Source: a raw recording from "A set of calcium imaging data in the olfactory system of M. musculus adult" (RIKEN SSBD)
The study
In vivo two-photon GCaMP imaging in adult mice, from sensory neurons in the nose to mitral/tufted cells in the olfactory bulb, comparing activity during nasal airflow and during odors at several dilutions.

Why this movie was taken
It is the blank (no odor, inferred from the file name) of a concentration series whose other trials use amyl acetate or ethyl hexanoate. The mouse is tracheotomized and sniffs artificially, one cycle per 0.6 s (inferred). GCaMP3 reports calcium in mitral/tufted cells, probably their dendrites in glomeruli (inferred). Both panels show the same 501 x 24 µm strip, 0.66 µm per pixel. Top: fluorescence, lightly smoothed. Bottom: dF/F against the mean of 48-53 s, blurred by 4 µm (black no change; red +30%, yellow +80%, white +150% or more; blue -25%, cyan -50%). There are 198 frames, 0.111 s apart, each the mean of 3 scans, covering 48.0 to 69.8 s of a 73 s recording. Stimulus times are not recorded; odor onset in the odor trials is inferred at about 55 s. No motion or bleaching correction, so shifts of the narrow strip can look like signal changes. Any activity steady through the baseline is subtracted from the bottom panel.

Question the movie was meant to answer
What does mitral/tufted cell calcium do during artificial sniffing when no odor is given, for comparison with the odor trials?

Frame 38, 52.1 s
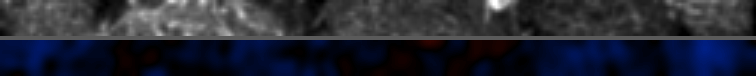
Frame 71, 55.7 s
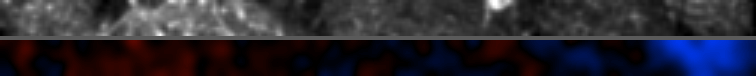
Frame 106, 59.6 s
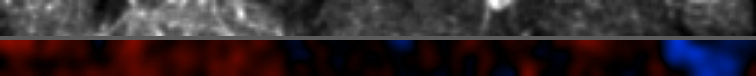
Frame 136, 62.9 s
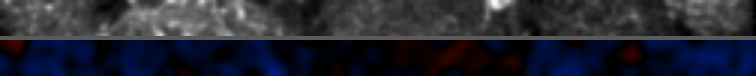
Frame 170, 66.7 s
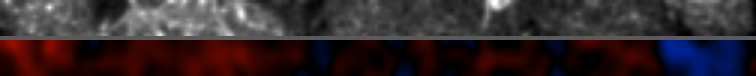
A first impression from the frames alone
A roughly 7 s low-calcium state with an abrupt end in a trial without odor. Frames and kymograph: this tuft cycles around its mean, drops at about 55.2 s right after a normal peak, stays about 13% low on average with the rhythm still riding on it, and returns to its mean within about two frames at 62.0-62.1 s. The window nearly matches the inferred stimulus period (odor responses start at about 55 s; this tuft's amyl acetate response ends at 61-62 s). Inference: mitral/tufted output of one glomerulus may be suppressed by a pressure or flow change at blank-valve switching, by loss of tonic sensory drive, or by lateral inhibition. If so, the blank is itself a stimulus and odor responses here are measured on a shifted baseline. A local focus shift is the main rival.

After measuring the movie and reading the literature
A no-odor trial dims one glomerulus, brightens others
In one trial meant to contain no smell, one spot of a mouse's smell-processing brain area dimmed by about a fifth to a quarter for 6.5 seconds while two other spots brightened slightly, close to when odor acts in other trials; whether switching the 'blank' caused it is untested.

This rests on one blank trial, and the tests that would settle its cause (a second blank, valve and flow records, a calcium-insensitive channel) cannot be run here.

Glomerular output in this blank is not flat. The far-right tuft cycles with each 0.600 s artificial sniff, 90-115 degrees later than the other glomeruli. After a normal peak at 54.86 s it drops and stays low until 61.85 s, when it recovers within two to three frames. All 11 sniff cycles in the window lie below -13%, against 2 of 24 outside. The drop is about 22%, or 15-28% depending on the unknown display offset, and the tuft ends 6-9% below its start.

Two of the four other glomerular regions brighten by 5-10% over nearly the same time; two show no step. For the tuft and both brightening regions this window gives the largest step of all 35 circular shifts. Autocorrelated surrogates give only p = 0.01-0.03, uncorrected, so chance remains serious.

Artefacts explain it poorly but are not closed. Registration finds at most a tenth of a pixel, while an imposed shift was recovered; the tuft's pixels scale together; sharpness is unchanged; the change stops at glomerular borders. The movie is an excerpt (48-69.8 of 73 s) of three-scan averages, smoothed and gamma-scaled. None of these steps would create a seven-second step of opposite sign in separate glomeruli, although the scaling alters its size and the excerpt limits the baseline to 7 s. A small axial shift of the single plane, even one driven by valve pressure, is possible. The tuft's rhythm relative to its mean falls from 0.149 to 0.106 but is 0.124 afterwards, so this does not separate dimming from loss of activity.

In 4 of 4 odor movies the first response comes at 54.97-55.08 s and the tuft's last full odor peak at 60.5-60.7 s. The low state starts about 0.3 s after the former but ends 0.5-1 s after the odor collapse, and its edges differ from those of the brightening regions. I infer, at about 0.5, that switching the blank line is itself a stimulus.

The mechanism is untested. Altered flow fits unchanged phase, as PMC12506969 reports from Iwata et al.. Loss of trace odor fits the tuft's sensitivity to amyl acetate, but not its unchanged phase or the rise of another amyl acetate-excited region. Lateral inhibition lacks a visible strongly excited source. Carry-over of the tested odors does not match the spatial profile.

The nearest opened paper, PMC6597857, already reports suppression of tufted cells by clean-air inhalation. What is left as new is the step-like, opposite-signed form in one blank. The probable source paper could not be read. The value is a caution to check blanks for shifted baselines.

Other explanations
1. Spontaneous slow fluctuation that falls in the stimulus window (about 0.3). For: one trial; strongly autocorrelated cycles (lag-1 0.67-0.85 in L, B, T); whole-trace AR(1) p only 0.01-0.03 before correction; a -21% cycle at 52.7 s; unequal edges. Against: largest step at this exact window in 3 of 5 regions; outside the window T and B are weakly positively related (+0.32), T and L -0.12. The other baselines are too short (7 s) to test for spontaneous low states. 2. Local focus shift, tilt or pressure-driven brain movement (about 0.15). For: single channel; B and L change in proportion to their mean; T's rhythm/mean in the window (0.106) is not clearly different from after it (0.124), so a simple dimming is not excluded by that measure; the imaged plane moves between trials (T structure r 0.57-0.86 with the blank). Against: shift <=0.1 px, sharpness unchanged, borders respected, neighbour D unchanged. A small axial shift in thick neuropil is not excluded, and a valve-driven movement would also be stimulus-locked. 3. Carry-over of the tested odors as sole cause (about 0.05). Against: spatial profiles correlate negatively or near zero (-0.59, -0.49, -0.40 amyl acetate; -0.15 ethyl hexanoate). 4. Bleaching, saturation, splice: not supported.

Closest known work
Nearest opened: PMC6597857 (passages), artificial inhalation, two-photon: 21 of 231 superficial tufted cells show inhalation-linked suppression, which can occur with clean air alone. Same: odor-free air can suppress output neurons. Differs: per-inhalation, single cells; here a seconds-long step on an ongoing rhythm. PMC3027679 (passages): rat mitral/tufted spontaneous activity under different deodorized-air flow; flow changed deliberately, electrical recording. PMC13116878 (passages): basal glomerular activity depends on airflow and slightly on ambient odor, small ups and downs in single glomeruli; awake, slow. PMC12506969 (passages): reports from Iwata et al. that nasal flow raises amplitude in several glomeruli without moving phase. PMC11908152 (passages): suppression growing with excitation elsewhere, odors only. Not readable: PMC6596515 (Wu et al. 2017, airflow patterns). What is left as new: only the step-like, opposite-signed change within one nominal blank.

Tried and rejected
Focus or lateral drift as main cause: registration with imposed-shift control, pixel regression and sharpness found nothing (first attempt failed on a software error). Carry-over of tested odors: profiles do not match. Whole-field change: C, D do not follow. My earlier argument that T's rhythm shrinks more than its mean: weakened, because rhythm/mean in the window (0.106) is close to that after it (0.124). My earlier permutation p of 0 in 300: dropped, replaced by autocorrelated surrogates and circular shifts. T's tonic level between trials as a test of odor removal: T/B is highest in the blank (0.65 vs 0.44-0.56) but T/cell is not (0.92 vs 0.68-1.20); unusable. Second blank: unavailable.

